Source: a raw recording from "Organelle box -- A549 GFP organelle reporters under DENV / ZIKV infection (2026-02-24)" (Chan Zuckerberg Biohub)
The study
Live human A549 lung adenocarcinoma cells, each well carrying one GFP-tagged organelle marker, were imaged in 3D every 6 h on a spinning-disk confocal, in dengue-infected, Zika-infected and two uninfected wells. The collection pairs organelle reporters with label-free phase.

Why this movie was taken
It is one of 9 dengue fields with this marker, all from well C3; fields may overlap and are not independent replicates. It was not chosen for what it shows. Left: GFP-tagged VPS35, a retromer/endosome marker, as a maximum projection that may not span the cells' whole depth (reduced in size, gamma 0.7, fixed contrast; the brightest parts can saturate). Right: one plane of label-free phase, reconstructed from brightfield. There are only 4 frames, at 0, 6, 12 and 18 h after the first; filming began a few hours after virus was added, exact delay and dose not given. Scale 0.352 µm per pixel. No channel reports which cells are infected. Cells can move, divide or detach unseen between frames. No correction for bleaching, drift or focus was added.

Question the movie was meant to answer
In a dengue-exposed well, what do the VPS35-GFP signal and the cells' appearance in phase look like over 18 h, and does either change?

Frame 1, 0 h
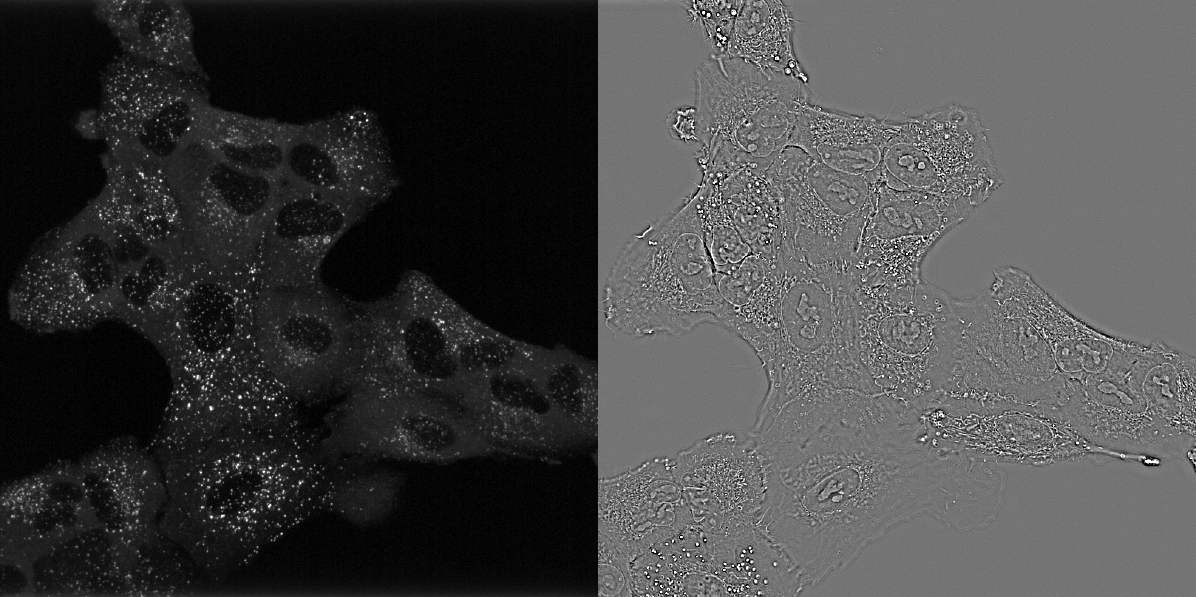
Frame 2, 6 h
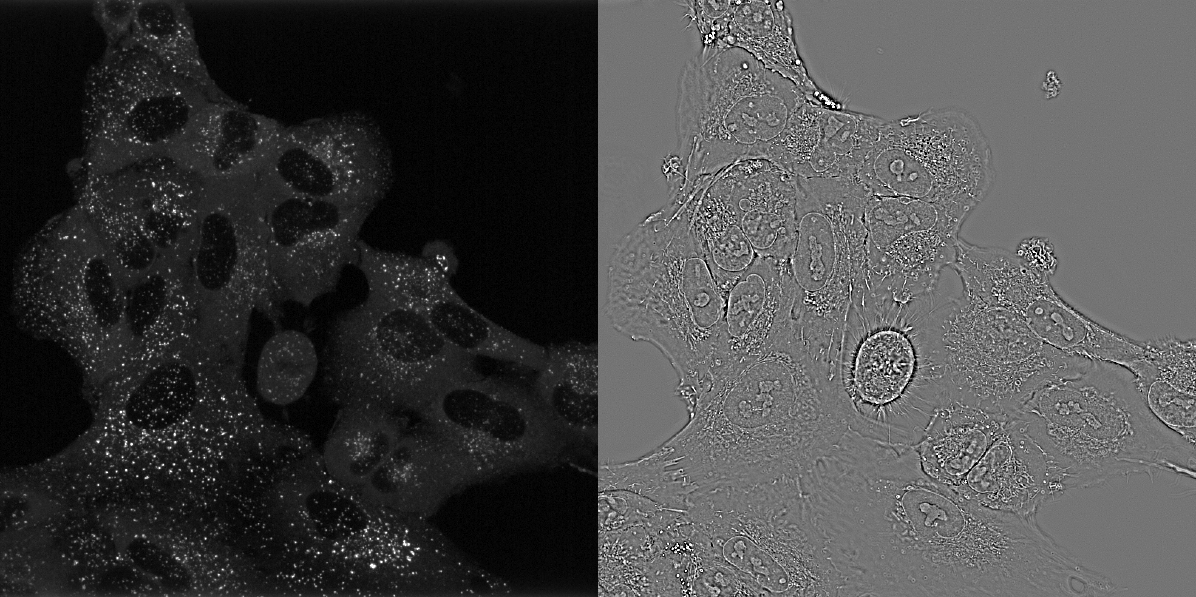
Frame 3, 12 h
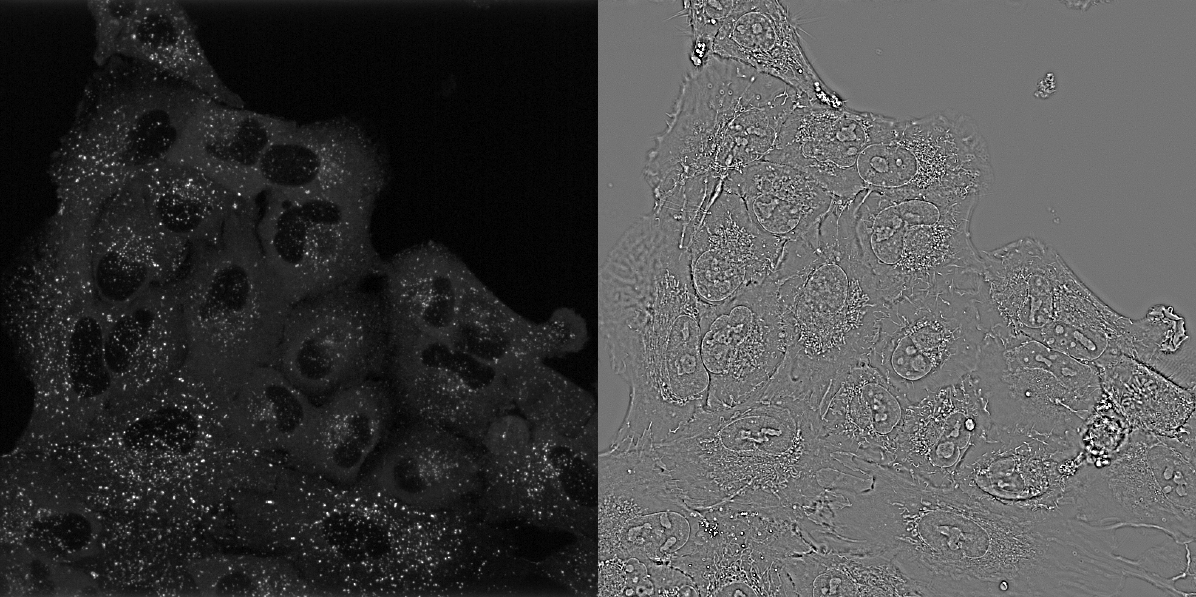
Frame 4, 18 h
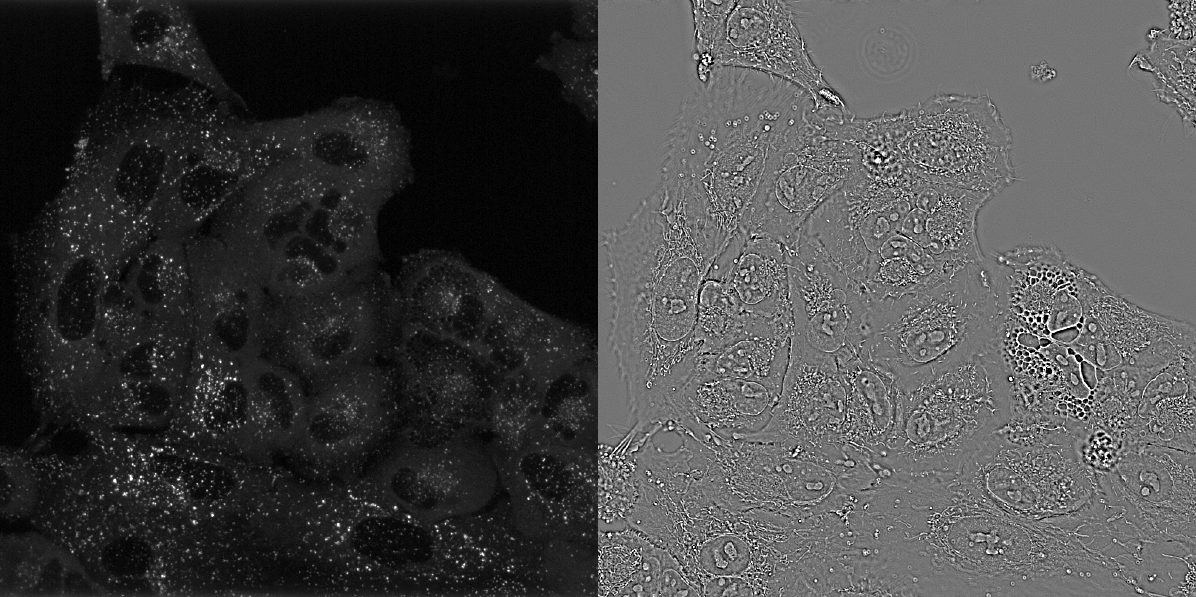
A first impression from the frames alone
Two neighbouring cells fill with honeycomb vacuoles within one 6 h interval while retromer stays punctate. Seen: at 12 h the cells here have ordinary granular cytoplasm. At 18 h tightly packed compartments, less dense in phase than cytoplasm, surround the nuclei, with a few larger branching clear spaces. They show as shallow gaps in the VPS35 haze, without bright rings. Both cells are still spread and attached. Established: fluid-filled vacuoles can come from swollen ER (paraptosis-like), endolysosomes (for example PIKfyve failure) or macropinosomes (methuosis), and flavivirus-linked vacuolation has been reported elsewhere. Inference: the missing VPS35 rim makes ordinary retromer-coated endosomes less likely but does not exclude swollen late compartments that have lost retromer. Two neighbours vacuolating together suggests sister cells, a shared local infection, or one binucleate or fused cell. The branching spaces could partly be gaps between the cells. Earlier notes found no comparable honeycomb in five comparison fields, but this is one site.

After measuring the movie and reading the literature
Two dengue-well cells suddenly fill with vacuoles
In one place in a dengue-exposed well, two touching cells filled with a honeycomb of fluid-looking compartments between two pictures taken 6 hours apart; which organelle swelled, and whether the virus was responsible, was not tested.

What could not be tested comes first: which organelle swelled, whether these cells were infected, and what happened next. There is no ER or lysosome marker, no z-stack, no viral antigen and no later frame.

Two touching cells at one site, in 1 of 6 movies, changed between 12 and 18 h. Their granular cytoplasm was replaced around both nuclei by packed, phase-dark, bright-walled compartments. A closed-wall detector counted 0, 1, 0 and 33 there over the four frames. Typical compartments were 1.5 µm across; three large ones were 21-26 µm². Phase is a single reconstructed plane, so neither projection nor averaging made the pattern, and GFP is independently lower at the compartments.

The first reader's 'branching spaces' are separate polygonal compartments, some flush against the nuclei. They are probably inside the cells, with a GFP-bright strip between the cells, but their GFP level equals that of nuclei. The maximum projection can add haze from other depths, so gaps or nuclear lobes are not excluded.

There is no continuous VPS35 rim: the profile rises smoothly outward, also with panels shifted by 1-2 px, whereas an injected rim of about a ninth of spot brightness is visible. Patchy retromer would escape this test. VPS35 spots persist (83 and 86 per 10^4 px at 12 and 18 h).

By eye the compartments seemed to spare the VPS35-rich area. Measured, that holds in one cell (12 of 51 spots close by, 20.1 expected) and not the other (16 of 43, 16.4 expected), and a tighter mask gave more spots in the vacuolar zone than outside it (126 v 85 per 10^4 px). I therefore keep swollen ER as the leading inference at only 45 %, with swollen late endosomes next.

None of five other movies, two of them uninfected, shows a clear honeycomb. DENV_4 at 18 h is a close second by whole-frame detector count, 49 against 55, from a blurred droplet patch and a cell with angular spaces that could be related. One site cannot link this to dengue.

The record reports nothing. The nearest paper opened, PMC7508361, shows paraptosis-like vacuolation in Zika-infected myoblasts; a review describes ER-derived vacuoles filmed in Zika infection. What remains new is small: this appearance in two cells of a dengue-exposed A549 well, with VPS35 imaged alongside. An ER-lumen reporter, antigen staining and blind scoring of all 35 VPS35 fields would settle it.

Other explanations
Swollen late endosomes/lysosomes: about 25 %. For: phase-lucent polygonal vacuoles are typical, and retromer can be lost or patchy. Against: no continuous rim, no spot enrichment at compartments in a check.
Macropinosomes/methuosis: about 12 %. For: large fluid-looking compartments. Against: none of the other cells shows it; 6 h spacing hides any precursor, so weak.
Swelling from osmotic or local injury, unrelated to virus: about 13 % (organelle unspecified). For: only 2 touching cells. Against: nothing specific; adjoining cells look normal, which rules out only a well-wide change.
Extracellular gaps or nuclear lobes for the large spaces only: about 20 %. For: their GFP equals nuclear GFP, and overlying haze in a maximum projection could hide a gap. Against: dark interior edge unlike the nuclei, GFP 4-8 times empty background, a GFP-bright strip between the cells.
Artefact: about 2 %. Sister cells, shared infection or one fused cell: not decidable; the bright strip argues against full fusion.

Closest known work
Nearest opened: PMC7508361 (passages read). Same: flavivirus with paraptosis-like cytoplasmic vacuolation. Differs: Zika, human myoblasts, verified infection, electron microscopy at 48 h.
PMC6971992 (passages read): review; ER-derived vacuoles by time-lapse and electron microscopy in Zika-infected cells, citing Monel et al. 2017 (PMC5470047, could not be opened). Same: live vacuolation. Differs: Zika, origin tested.
PMC8121593 (passages read): dengue exposure vacuolates blood mononuclear cells, 82.5 % v 24.1 % mock. Same: dengue exposure. Differs: phagocytes, TNF-linked.
PMC10264389 (passages read): drug-induced ER stress widens the nuclear envelope to about 120 nm in mouse fibroblasts. Differs: far smaller, no virus.
PMC9640912 (word search only): dengue ER live reporter; no match for vacuol, dilat, swell or A549.
PMC9555206 (abstract only): Zika vacuoles in neural progenitors.
Left as new: 2 cells in a dengue-exposed A549 well, with VPS35-GFP imaged alongside, showing no continuous retromer rim.

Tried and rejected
Dark-blob count: did not discriminate, replaced by the closed-wall detector, which still ranks DENV_4 second. Search for ring-shaped VPS35 bodies as a positive control: failed; replaced by injected synthetic rims. My first wording that no compartment was near the endosome cluster: rejected, as 28 of 94 spots lie within 3 px of one. Large compartments identified by GFP: rejected, not distinguishable from nuclei. ZIKV_1 bright-walled lobes at 12 h: GFP-dark, read as nuclear lobes. Loss of VPS35 spots: not found.

